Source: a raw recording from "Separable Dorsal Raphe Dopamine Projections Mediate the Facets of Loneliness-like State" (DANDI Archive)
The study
The authors image central amygdala neurons with a head-mounted one-photon miniature microscope through a GRIN lens in freely moving DAT-Cre mice. Dorsal raphe dopamine neurons express red-light-gated ChrimsonR or, as control, only tdTomato. They test how this dopamine input and social isolation affect amygdala representation of social and non-social stimuli.

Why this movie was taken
It is one of many sessions, group-housed with or without red light, or after 24 h isolation. This is male C442 (dominant rank), a tdTomato control, isolated for 24 h, no red light. Neurons express GCaMP7f (brighter when active). Left: spatially filtered fluorescence. Right: same field, each pixel minus its 25th percentile in this clip, lightly smoothed, so steady signal is removed. An outer ring is the lens rim and can flicker with motion; dark halos round active cells come from the filter. The clip runs 59.7 s (200 frames, about 0.3 s apart, each averaging 6 raw frames), starting 7.7 min into a 16 min recording, by protocol when a juvenile mouse and an object are present. Approach times are not given; no behaviour is shown. The authors had band-pass filtered and motion-corrected the movie. Scale not recorded; the view may be rotated or mirrored. The excerpt was not chosen for content and may be uneventful.

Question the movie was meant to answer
Which parts of the field, if any, change in fluorescence during this minute, when, and are the changes cell-like or due to motion?

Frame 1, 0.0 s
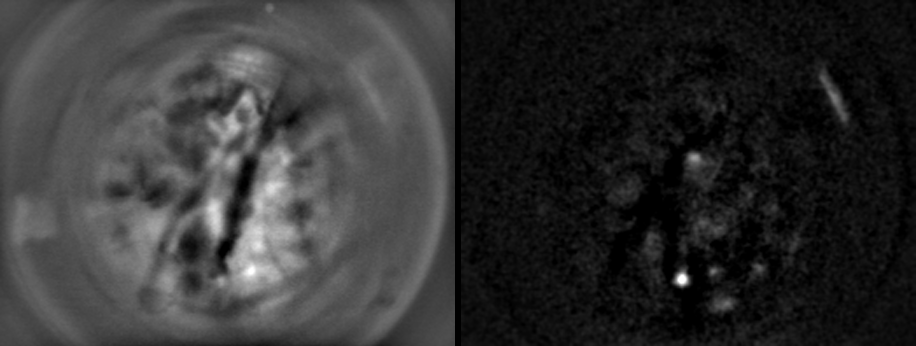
The central amygdala is built mostly of GABAergic neurons that inhibit one another and project to brainstem and hypothalamic targets; in slices of its lateral part about 29% of tested pairs are connected, mostly one-way [PMC5364643]. Other work shows that they weigh the salience of threats, rewards and social partners. Dopamine from the dorsal raphe is one input that may tune them, and isolation is thought to engage it [PMC4752823]. Here that input is left alone: this dominant male carries only tdTomato and gets no red light, so any activity comes from his own circuits after 24 h alone, with a juvenile and an object present. When a neuron fires, calcium enters through voltage-gated channels and GCaMP7f brightens, then dims as calcium is cleared; in mouse cortex it halves in about 1.2 s at most [PMC10060165], so bursts outlast single spikes.

At this moment activity is sparse. One neuron is well above its own baseline, a compact, soma-like spot near the end of a long dark band that is probably a blood vessel absorbing light. A second, dimmer cell sits further along the vessel, and a few weaker spots may be modestly active or out-of-focus cells. Broad haze probably mixes neuropil and deeper cells. The thin streak near the lens edge runs along the rim; it could be rim flicker or an off-axis cell smeared by lens astigmatism, which grows steeply toward the edge [PMC10838304]. One frame cannot show whether the bright cell is rising or decaying.

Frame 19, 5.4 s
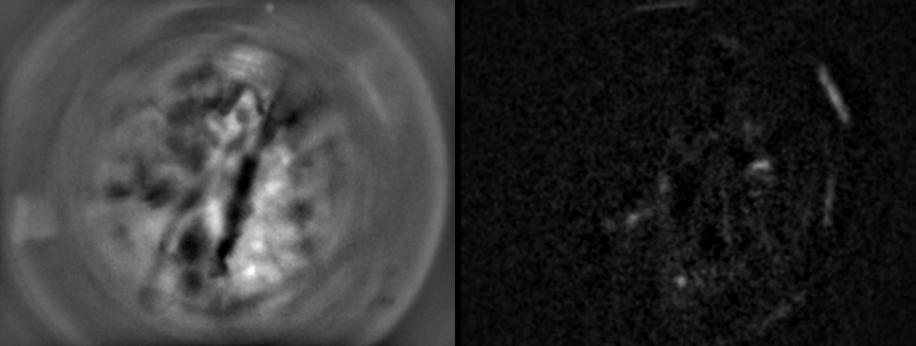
The active neurons are falling quiet, and the two brightest end their events on separate schedules. The soma near the vessel's end was already at or past its peak: it halves in about 2.4 s, recovers slightly at 3.0 to 3.3 s, and is still above baseline at 5.4 s. That is slower than GCaMP7f usually decays, so the cell probably keeps firing at a falling rate, or clears calcium slowly. The second cell brightens until about 0.9 s, then fades to roughly a third of its peak by 3.6 s. Briefer events come from other compact spots, one beside the middle of the vessel at 1.2 s and one nearer its end at 2.7 s, each down to half within about a second. The staggered timing argues against a single shared brightness change.

The diffuse haze of the first second fades as the contrast of the whole tissue recovers, bright areas gaining while dark ones deepen, with no measurable sideways shift. A change of focus or blood volume explains that better than neuropil falling silent. Some later elongated patches change shape and are also better explained that way. One spot at 4.2 s, however, rises within a frame and decays over about a second, so a brief neuronal event is possible there.

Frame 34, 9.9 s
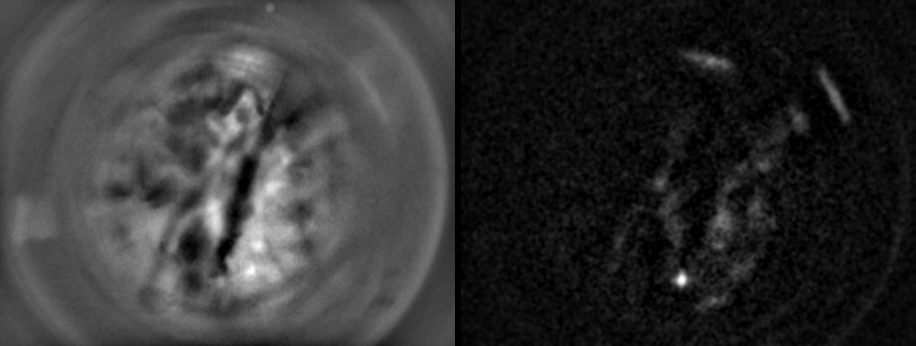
The neuron near the vessel's end fires again, more strongly than at the start of the clip. It had never fully returned to baseline, then brightens sharply in place between 6.0 and 6.9 s, stays high through 8.4 s and is dimming, though still bright, at 9.9 s. A fast rise with a plateau lasting more than a second fits sustained firing that keeps calcium entering, rather than a single brief burst.

A neighbouring soma-like spot joins within about half a second, peaking at 7.2 s and falling to half by about 9.0 s. It lies at the site of the brief event at 2.7 s, so it is probably the same neuron firing again. The faint strand between the two cells could be a dendrite, but similar lines appear elsewhere at 6.9 s, so a vessel edge is possible. Overlap alone does not show that they are connected. A third compact spot, beyond the vessel's opposite end, jumps to its peak at 6.9 s and falls to less than half by 7.8 s, probably a brief burst.

By 9.9 s, long bands brighten on both sides of the vessel as contrast rises across the whole tissue. A focus change or changing blood volume probably explains them better than somatic firing, though neuropil may contribute.

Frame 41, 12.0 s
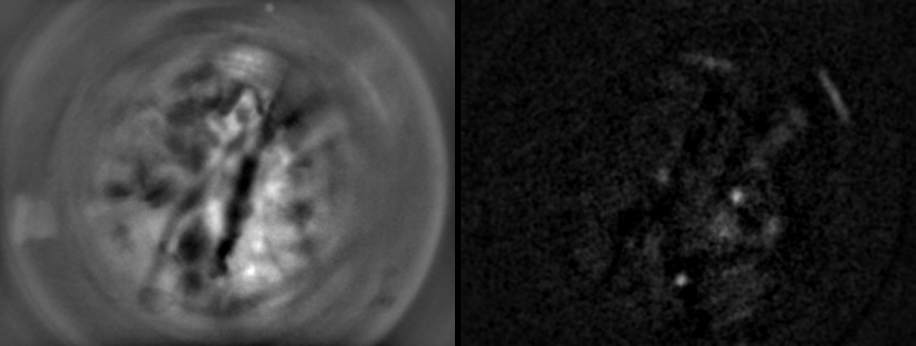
Activity is shifting between cells: the neuron at the vessel's end winds down while another, beside the vessel's middle stretch, switches on. The first dims gradually in place from about 10.2 s and is still clearly above baseline at 12.0 s. As in its earlier event, this tail is long for GCaMP7f, so firing probably tapers off, or this cell clears calcium slowly each time.

The newly active cell is lost in the haze at 11.4 s, distinct at 11.7 s and slightly brighter at 12.0 s, a fast, compact rise that fits the start of a burst. A less sharply defined spot nearby strengthens around 11.4 to 11.7 s, then weakens, and may be a cell slightly out of focus. The handover could reflect mutual inhibition or separate inputs; timing alone cannot tell.

The long bands merge into a broad patch beside the vessel that fades after 10.5 s, in step with the contrast of the whole tissue, which peaks at about 10.2 s. That favours focus or blood volume, with neuropil possibly contributing.

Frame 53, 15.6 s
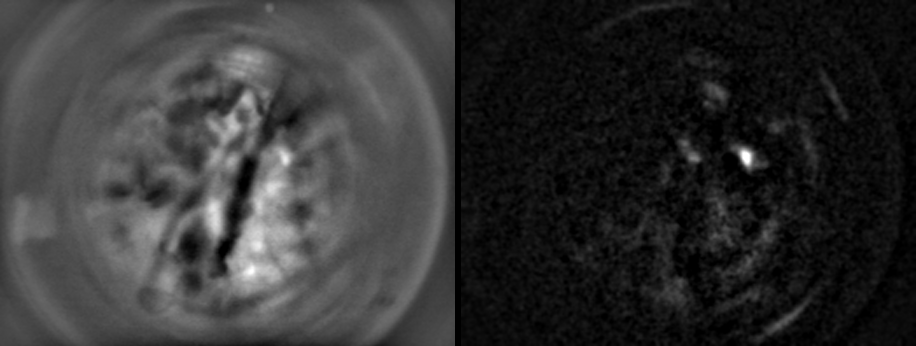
A previously quiet neuron beside the vessel, toward the end away from the first cell, now dominates the activity. It emerges from a diffuse patch at 13.8 s, is compact by 14.4 s and keeps brightening in place through 15.6 s, when it also stands out in the filtered image. GCaMP7f can rise faster than this, so the ramp probably reflects continued firing that adds calcium faster than the cell clears it. Its dark flank fits the filter halo.

Across the vessel, a close pair of spots strengthens over the same period, peaks near 15.0 s and is already dimming by 15.6 s. One member lies where the second cell was active at the start, so it is probably that neuron again. Shared input could recruit the pair and the dominant cell together.

The neuron that fired at 2.7 and 7.2 s flashes again at 13.2 s, just before this shift. The mid-vessel cell from 12.0 s is only briefly active, weaker by 12.6 s and nearly lost by 13.5 s, while the neuron at the vessel's end sinks close to baseline by 14.4 s. A streak along the lens rim switches on at 15.6 s. It could be movement or an off-axis cell smeared by the lens, but the dominant cell's rise began before it.

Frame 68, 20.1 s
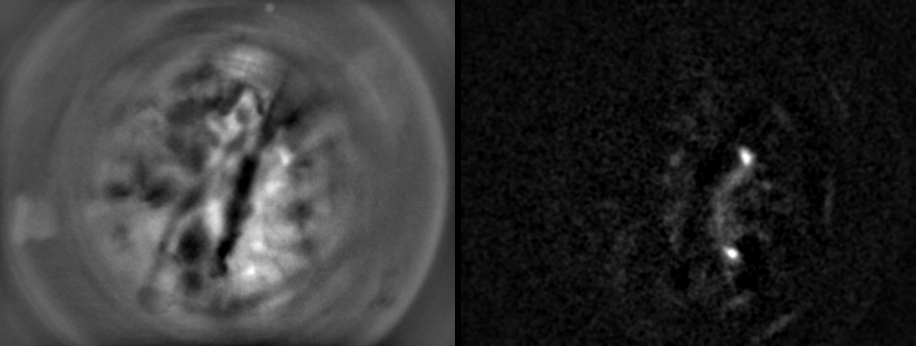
The dominant neuron keeps a high calcium load throughout, peaking at about 16.2 s. The baseline-subtracted view is clipped at its top, and in the filtered image the cell has already lost more than a third of its peak by about 20.1 s, in a smooth decline. That is far slower than GCaMP7f decay in other neurons, so either firing continues at a falling rate or this cell clears calcium unusually slowly. It stays compact and in place.

Other cells join only briefly. The mid-vessel neuron from 12.0 s flares again at 16.8 to 17.4 s and is down to half by 18.0 s. Weaker spots appear from 18.0 to 19.2 s nearer the vessel's end; one, at 18.6 s, is at the site of the neuron that fired at 7.2 and 13.2 s. The pair across the vessel falls below half by 17.1 s, so any shared drive did not sustain both sides.

By 20.1 s a second strong, soma-like cell has switched on there, absent at 19.2 s. A curved band appears with it as tissue contrast rises everywhere, so the band does not show that the two cells are connected. A tissue-edge streak that jumps up by 17.7 s and decays over about two seconds behaves like a calcium event and may be an off-axis neuron, so it is weak evidence for movement.

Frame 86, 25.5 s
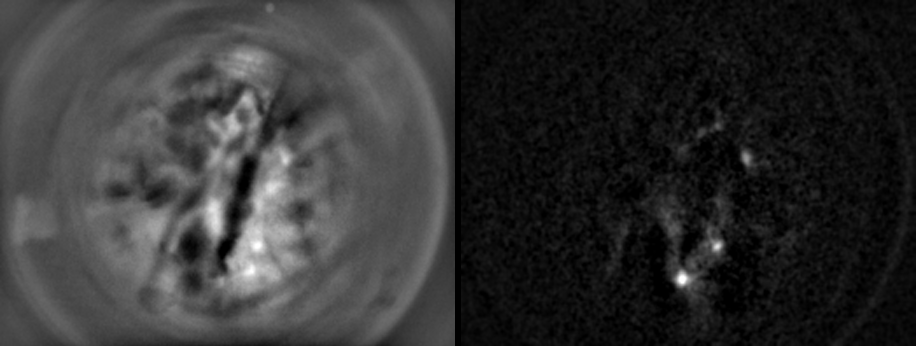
Activity moves to the vessel's end while the long-dominant neuron winds down. That neuron dims smoothly in place and is still above baseline at 25.5 s, more than 11 s after it began. No step or renewed rise marks separate bursts, so either its firing thins out gradually or calcium clears slowly.

The second strong cell from 20.1 s halves in about 1.2 s, flickers up slightly at 21.6 to 21.9 s and is weak by 22.8 s, as expected for a short burst. The neuron at the vessel's tip, at the same place as the one active at the start, appears by 20.7 s, peaks near 21.9 s and decays until 24.6 s. It then brightens again by 25.5 s, so it probably fires two separate bursts. Its first event outlasts the surrounding bands, favouring real activity. Close by, another compact spot emerges at 24.6 s, peaks at 25.2 s and is already dimming at 25.5 s. It is offset from the faded strong cell and matches the site active at 7.2, 13.2 and 18.6 s, so this neuron keeps returning.

The curved band breaks up by 21.0 s while the dominant cell remains bright, weakening the case for a dendritic link.

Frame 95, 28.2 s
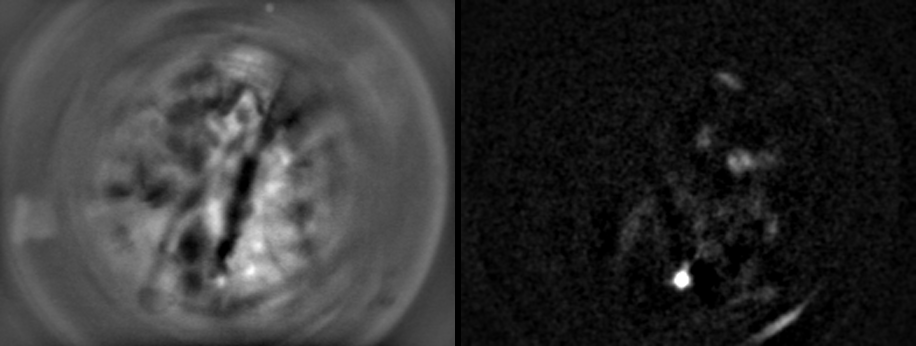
The neuron at the vessel's tip now dominates. It brightens in place from 25.5 s, and although the baseline-subtracted view saturates by about 26.4 s, the filtered image shows it still climbing to about 27.9 s, to nearly twice the peak of its event at 21.9 s. A rise lasting more than two seconds needs repeated firing that keeps calcium entering. The bands flanking it are gone by 26.4 s while the soma strengthens, so they did not produce this second event.

Its neighbour dims by 26.4 s and leaves a diffuse patch by 27.0 s, consistent with a short burst. A thin strand runs from the bright soma toward that patch and shrinks to a stub by 28.2 s. It could be a proximal dendrite, although a vessel edge remains possible.

The long-active neuron loses its compact outline by 27.3 s because a second spot right beside it brightens, peaking at 27.6 to 27.9 s, while its own signal stays nearly level. A neighbouring neuron may have fired, with neuropil adding to the broad patch. A rim streak rises by 27.6 s at the same place as at 15.9 s and again fades over seconds. That repeat looks like a smeared off-axis cell at least as much as movement.

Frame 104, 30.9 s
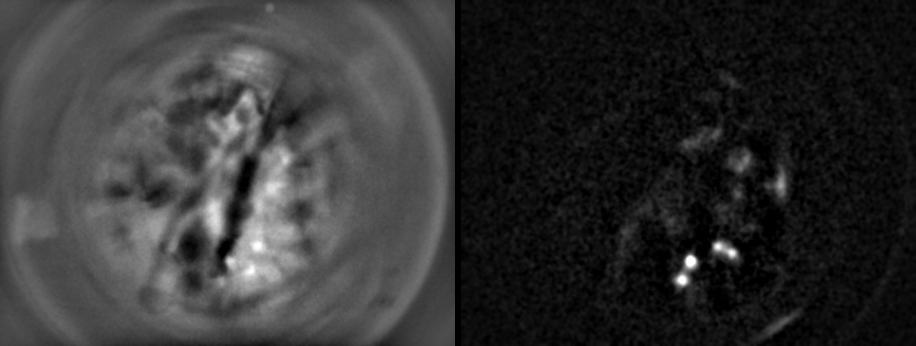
Activity spreads from one neuron to a small cluster around the vessel's end. A second compact spot lights up against the dominant tip neuron by 28.8 s, grows through 29.4 s and stays bright. It sits where the stub was, so that stub now looks more like this cell's onset than a dendrite. The tip neuron has lost about half its signal by 30.6 s, a fall partly hidden by display saturation, while its partner is then at its peak. The two therefore have separate calcium dynamics, though shared input could still start both.

Farther along the same flank of the vessel, the mid-vessel neuron that fired at 12.0 and 17.1 s flares at 29.4 to 29.7 s, close to the formerly dominant neuron, and has largely faded by 30.6 s, fitting a brief burst. The dim, two-lobed signal beside it is the formerly dominant neuron, still decaying, next to the neighbour that joined at 27.6 s.

A close pair, faint at 30.6 s, brightens sharply by 30.9 s. Its members lie where the repeatedly active neighbour and the strong cell of 20.1 s were, so both are probably firing again, this time almost together. Elongated bands appear at the same moment, suggesting a focus change or movement, but the pair's compactness and the two stationary tip cells favour real firing.

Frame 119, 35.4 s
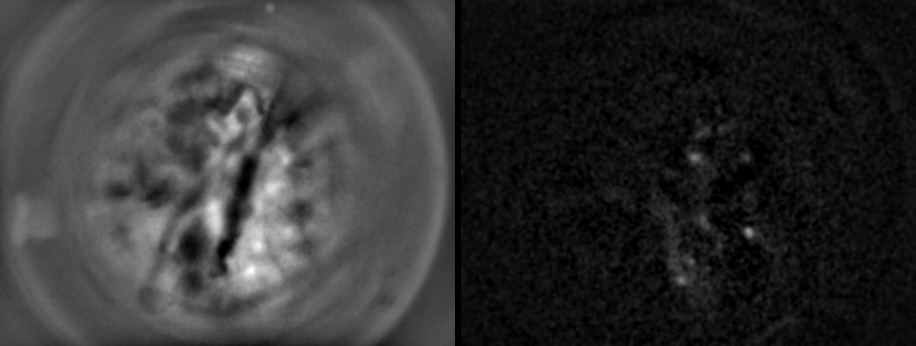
The cluster around the vessel's end winds down together, but each cell at its own pace. The tip cells dim in place from 30.9 s and the close pair from about 31.2 to 31.5 s. In the pair, the member farther from the vessel's tip fades first, halving in about 1.2 s as it did after 20.1 s, while its partner takes about 2.7 s and is faint by 34.8 s. Of the two tip cells, the one nearer the pair falls faster, halving in about 1.5 s against about 3 s, and the other is still faintly above baseline at 35.4 s. Because the faster and slower cells keep their earlier pace, part of the difference may lie in how each clears or buffers calcium, rather than in how its firing tapers. A shared input may have weakened, but the unequal decays show that the cells are not locked together.

Just beyond the pair, another compact spot appears by 33.9 s, dims at 34.2 to 34.8 s and returns by 35.1 s, probably a different neuron firing separate short bursts. A fainter spot across the vessel at 35.4 s lies at the site active at the start and at 15 s, but is too weak to call a burst.

Arching bands that join and fade from 33.0 s follow vessel-like contours, so focus or blood volume explains them better than dendrites.

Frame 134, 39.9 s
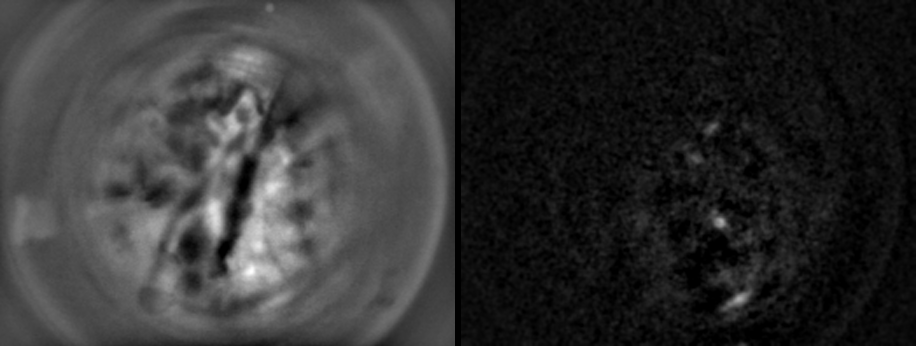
The network falls nearly silent, then one neuron switches on. Of the two most distinct spots at 35.4 s, on opposite sides of the vessel, one is gone by 36.0 s, as expected when a short burst ends and calcium is cleared. The other peaks at 36.0 s, weakens by 36.9 s and is lost by 37.8 s, so the two do not share one time course. It lies where the second cell was at the start, so that neuron probably fires again. A weak flicker follows at 37.2 to 37.5 s in the tip neighbour that was strong at 29 to 33 s, reaching about a fifth of its peak. After that almost no soma-like signal remains until about 39.6 s. This lull could reflect weaker excitatory drive or stronger local inhibition; the movie cannot separate them.

By 39.9 s, a compact, soma-like spot close beside the vessel is distinct where little signal stood at 39.0 s, so a new burst has probably begun.

Arching bands at 36.9 and 39.0 s suggest focus change or movement. The elongated streak along the tissue edge from 39.0 s is less clear: it rises within two frames, decays over about two seconds and repeats the site and time course seen at 17.7 s, as a smeared off-axis neuron would. A faint spot reappears where the 36.0 s cell was, too weak to call a second burst.

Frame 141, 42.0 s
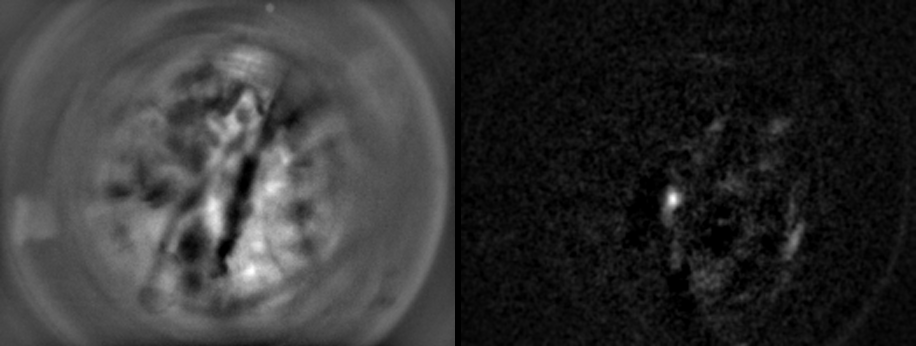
The single active neuron completes a short burst, and activity then probably passes to a cell across the vessel. The first cell peaks at about 40.2 s, is down by a third at 40.5 s and nearly lost by 41.1 s. That matches the roughly one-second clearance of GCaMP7f calcium signal, so firing probably stopped abruptly, and it shows that the indicator in this tissue can report a fast decay. The faint spot farther along the vessel strengthens only slightly and blurs out, still too weak to call a burst.

The new signal starts at 41.7 s as an elongated strip along the vessel's flank, then concentrates by 42.0 s into a bright, soma-like core while the lower part of the strip does not grow. That selective brightening favours a neuron starting to fire. However, the strip follows a bright tissue border and has dark flanks, so a focus change may add to it; the motion-corrected field shows no measurable sideways shift. A new streak along the opposite tissue edge rises at the same time. Whether the core persists in place will help separate firing from focus.

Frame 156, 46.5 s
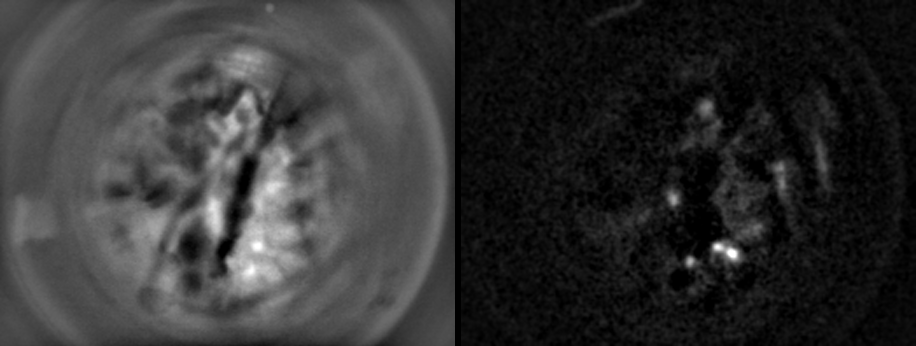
Activity re-forms around the vessel's end after the lull, while the neuron across the vessel proves real and fires twice. That neuron keeps its compact core through 42.6 s as the strip below it fades, settling the doubt in favour of firing. It is dim by 44.4 s, then brightens again in the same place by 45.6 s and is falling by 46.5 s, so it probably fires a second burst before calcium from the first has cleared.

A neuron at the vessel's tip, the partner cell of 28.8 to 33 s, starts faintly at 43.5 s, is strong by 43.8 s, peaks near 44.7 s and then decays. Next to it, the repeatedly active cell flares at 45.0 s and returns more strongly by 46.5 s, together with its brighter neighbour. These two are the close pair of 30.9 s, and again they switch on within about 0.3 s of each other. That repeat points to a shared input to the pair, while the wider cluster's staggered onsets argue against one synchronous drive.

Two spots toward the opposite end at 44.4 s are brief. The patches at 46.5 s accompany a rise in contrast across the tissue, suggesting focus or blood volume, with neuropil possibly contributing.

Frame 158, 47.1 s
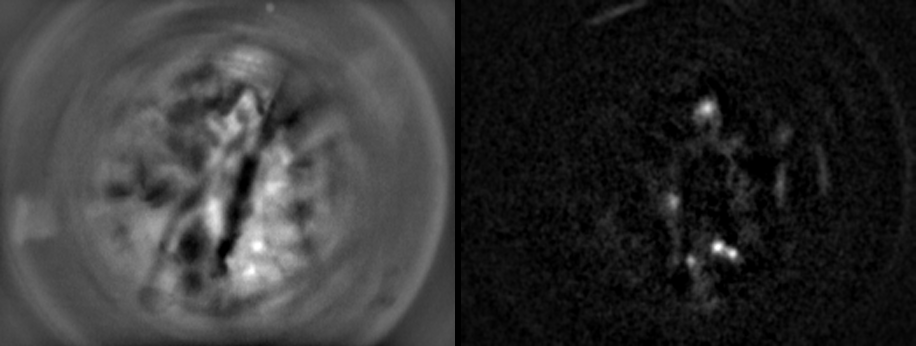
The two adjacent neurons near the vessel's end swap rank as a shared burst fades. The one farther from the vessel peaks at 46.5 s and dims at each step; the one nearer the vessel is still rising then, peaks at 46.8 s and is itself slightly dimmer at 47.1 s. The exchange is therefore a peak offset of one frame followed by unequal decay. The farther cell also decayed faster when the pair fired together at 30.9 s. A single change in focus would not readily move neighbouring cells differently, so they probably differ in calcium clearance or in when firing stops. Twice rising together is the opposite of what strong mutual inhibition between them would predict, so offset or shared input with cell-specific decay is the simpler reading.

Beyond the vessel's opposite end, a soma-like spot strengthens steadily in place, so a neuron there is probably starting a burst. Its fuzzy, lopsided outline suggests that it is out of focus or mixed with neuropil. The neuron across the vessel and the weaker cell at the tip decline gradually.

The broad patch largely fades by 47.1 s while the compact cells persist, which supports focus, blood volume or neuropil for the former and firing for the latter.

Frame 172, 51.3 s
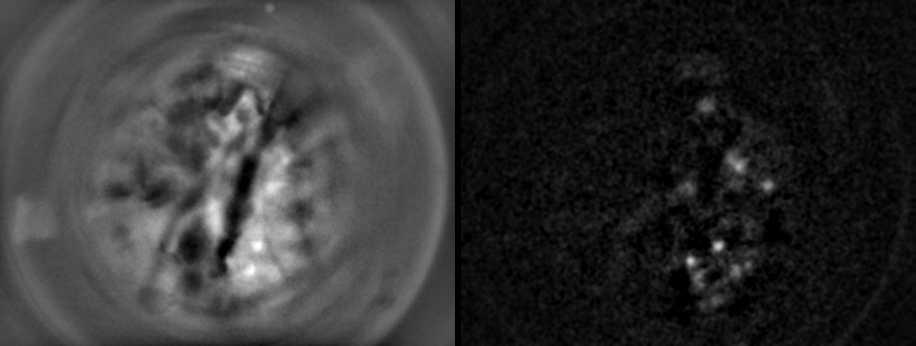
The cluster around the vessel's end re-ignites one cell at a time. Of the adjacent pair from 47.1 s, both have fallen below half by 48.6 s, while the tip neuron, weak at 47.7 s, climbs to a strong peak at 49.2 to 49.8 s. By 49.8 s a neighbour on its far side has switched on, and the pair member nearer the vessel fires again without its former partner, so the two are not always recruited together. The tip cell dims from about 50.1 s and its neighbour halves within about 1.2 s, while the returning cell holds until 50.7 s, so a local drive probably recruits them with different strengths and delays.

The neuron beyond the vessel's opposite end peaks at 47.4 s, halves in about 3 s, then levels off at roughly 40% of its peak, so some firing probably continues. The one across the vessel is faint by 48.6 s.

The mid-vessel neuron fires again at 48.6 to 49.2 s and gives way to a patchier spot nearer that opposite end, brightest at 51.3 s with a second compact spot beside it; these are probably different cells. The patchier one lies at the site that brightened at 27.6 s. The long arc at 48.6 s vanishes by 49.2 s as the tip soma strengthens, so a change in the tissue background explains it better.

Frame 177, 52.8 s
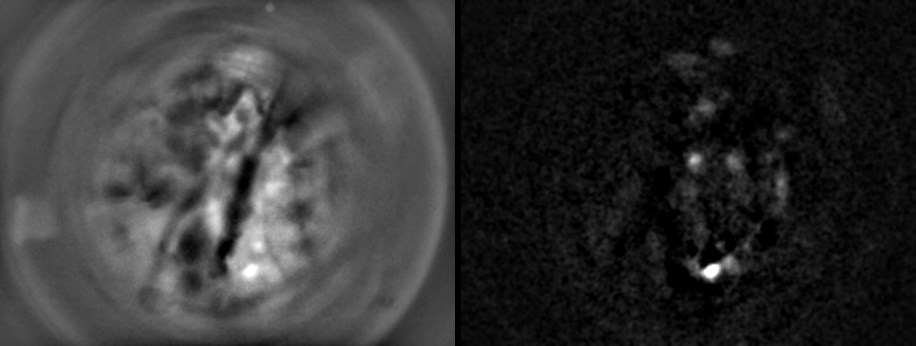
A neuron in the cluster around the vessel's end fires strongly and takes over local activity. It is barely above baseline at 51.6 s, compact by 51.9 s, then climbs in place to the top of the display range by 52.5 to 52.8 s, also brightening in the filtered image. A rise over about a second fits a burst adding calcium faster than it clears.

The spot nearest the vessel's end briefly strengthens at 51.9 s, then fades, while the repeatedly active soma nearby dims steadily. A softer neighbour on the other side grows from 52.2 s, probably a second recruited cell, although scattered light may add to it. The thin strand beyond could be a dendrite or a small vessel edge.

Farther along, the patchy cell peaks at 51.9 s and then declines, and its compact companion is nearly lost by then. Across the vessel, one spot fades as another appears by 52.5 s; the newcomer is at the site active at the start, at 15 s and at 36 s.

A tissue-edge streak rises by 51.9 s, peaks near 52.2 s and halves in about a second. Tissue contrast also peaks then, so movement or focus may contribute, but an off-axis cell smeared by the lens would look the same. The dominant soma keeps brightening as the streak weakens.

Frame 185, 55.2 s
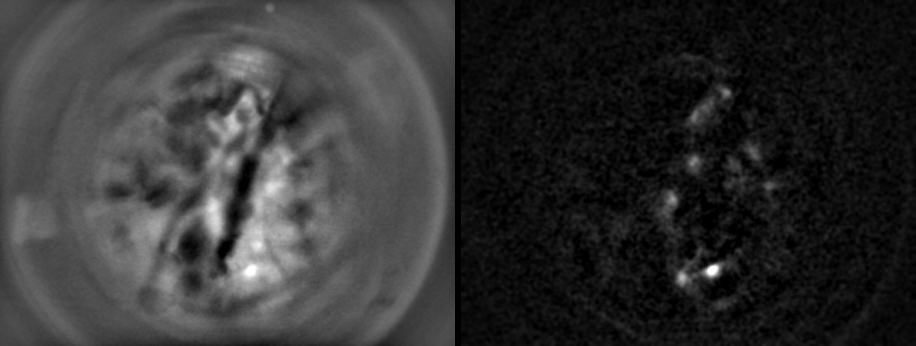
The dominant neuron near the vessel's end sustains its event and then begins to wind down, while a second cell joins at the vessel's tip. The first stays at the top of the display range to about 54.3 s, then shrinks and dims in place, so firing probably continued past its rapid onset before tapering. Its softer neighbour is already faint by 54.0 s; this favours a separate, briefer event over scattered light, although saturation could hide early dimming in the dominant soma.

The tip cell is faint at 54.0 s, peaks near 54.9 s and is dimmer by 55.2 s, fitting a short burst. The strands beside it could be dendrites, but one precedes its onset and follows the vessel border, so an edge shift is possible and no connection is shown.

Across the vessel, the compact neuron peaks around 53.1 to 54.0 s and decays, as another spot emerges at 54.9 s and strengthens, probably a different cell. The elongated patch toward the vessel's opposite end and weak flank spots may include neuropil or movement.

